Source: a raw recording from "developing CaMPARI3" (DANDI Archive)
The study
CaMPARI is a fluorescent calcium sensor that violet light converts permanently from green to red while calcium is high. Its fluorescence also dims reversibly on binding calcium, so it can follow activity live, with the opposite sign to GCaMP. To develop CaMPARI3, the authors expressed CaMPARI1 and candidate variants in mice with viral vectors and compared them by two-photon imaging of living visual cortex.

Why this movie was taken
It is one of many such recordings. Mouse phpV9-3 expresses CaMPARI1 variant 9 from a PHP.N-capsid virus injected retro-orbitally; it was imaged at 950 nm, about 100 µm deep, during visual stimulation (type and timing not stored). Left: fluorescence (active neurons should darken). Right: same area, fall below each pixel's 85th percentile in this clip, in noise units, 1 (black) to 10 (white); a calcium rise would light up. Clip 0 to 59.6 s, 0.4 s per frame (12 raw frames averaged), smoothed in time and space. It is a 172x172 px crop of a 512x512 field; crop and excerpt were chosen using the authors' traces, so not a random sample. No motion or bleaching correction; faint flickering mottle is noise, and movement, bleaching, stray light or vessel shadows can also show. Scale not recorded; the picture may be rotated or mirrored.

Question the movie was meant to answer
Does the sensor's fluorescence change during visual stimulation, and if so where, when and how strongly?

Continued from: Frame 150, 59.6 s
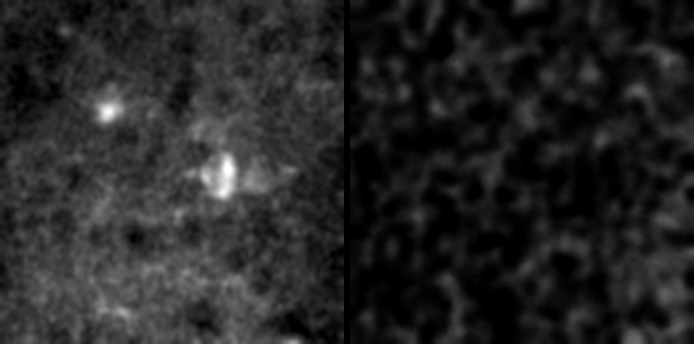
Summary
Neurons in superficial visual cortex admit calcium when they spike, then pump it out. Calcium-bound CaMPARI dims reversibly, so an active cell should darken and recover. Over this minute the whole field dimmed together seven times at a regular spacing of about 8 s, with falls near 4.0–4.4, 12.4, 20.4, 28.4, 36.4, 44.4 and 52.4 s, each reaching its low point about a second later and recovering over one to four seconds. A further strong dimming near 24 s and weaker ones do not fit that rhythm. Many axons and dendrites were probably active together; light, blood flow or slight movement could contribute.

The round cell gave the clearest individual response at 34.8 s, over neuropil that dimmed only slightly. It also darkened at 6.8, 24.4, 38.8–39.2 and 52.8–53.2 s. The elongated cell's faint neighbour probably responded at 5.2–7.2, 12.4–13.2 and 20.8–25.2 s, and the elongated cell more weakly at 36.8–41 and 45–46.4 s. The resting level sank about 4% between 10 and 57.6 s, probably by bleaching or drift.

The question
Yes, fluorescence changes, and part of the change is probably driven by vision. The round cell at 34.8 s loses about a fifth of its displayed brightness and passes the top of the 10-unit range, with half the fall reversed within about 1 s, while the field falls only about 3%. Without a stored detector offset, the displayed percentages are not true fractional changes.

The shared dimming, about 2 to 10% of displayed brightness, follows one 8 s cycle in all seven repeats, beginning about 4 s after each 8 s mark counted from the recording's start. A second recording of this mouse and one from a variant-13 mouse dim at the same point of that cycle; three other recordings show no clear field-wide fall there. The whole recording lasts about 321 s, which fits forty trials of 4 s blank and 4 s moving grating, as in earlier sensor tests (PMC4846379); CaMPARI imaging at this wavelength has used 4 s gratings followed by 4 or 8 s of gray (PMC9871923). If that was used here, the 34.8 s burst fell in a blank period and was probably spontaneous, while the 52.8 s response and the neighbour's first three rises fell in, or began in, grating periods. The stimulus times themselves are not stored, so this remains an inference.

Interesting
1. The neuropil dims at a regular 8 s spacing, often without a strong soma response. Confidence in the rhythm is high; that the stimulus sets it, moderate to high; that it is calcium, moderate. Neuropil responds reliably to gratings in this cortex (PMC5519560), but calcium-insensitive GFP also dims to gratings, through blood vessels (PMC12119086). The same recording with such a fluorophore would separate these. The tissue moves sideways by a fraction of a raw pixel and keeps its fine contrast, so movement is unlikely to be the main cause.

2. The bright cells are active at different times: the round cell's largest response is off the 8 s rhythm, and at 52.8 s it darkens strongly while the elongated cell falls less than the neuropil; at 36.8 s and 45.6 s the elongated cell leads. Their spiking or stimulus preference may differ. Confidence in the difference is moderate to high; in its cause, low. Stored stimulus times and directions, with targeted patch recording, would test this.

3. The neighbour's signal at 20.8–25.2 s starts with one shared dimming and outlasts the next. It could reflect its own slower-clearing calcium, or a focus shift at its edge, because its outline changes. Confidence in calcium is low to moderate. Fast volumetric imaging would show whether its total fluorescence really falls.

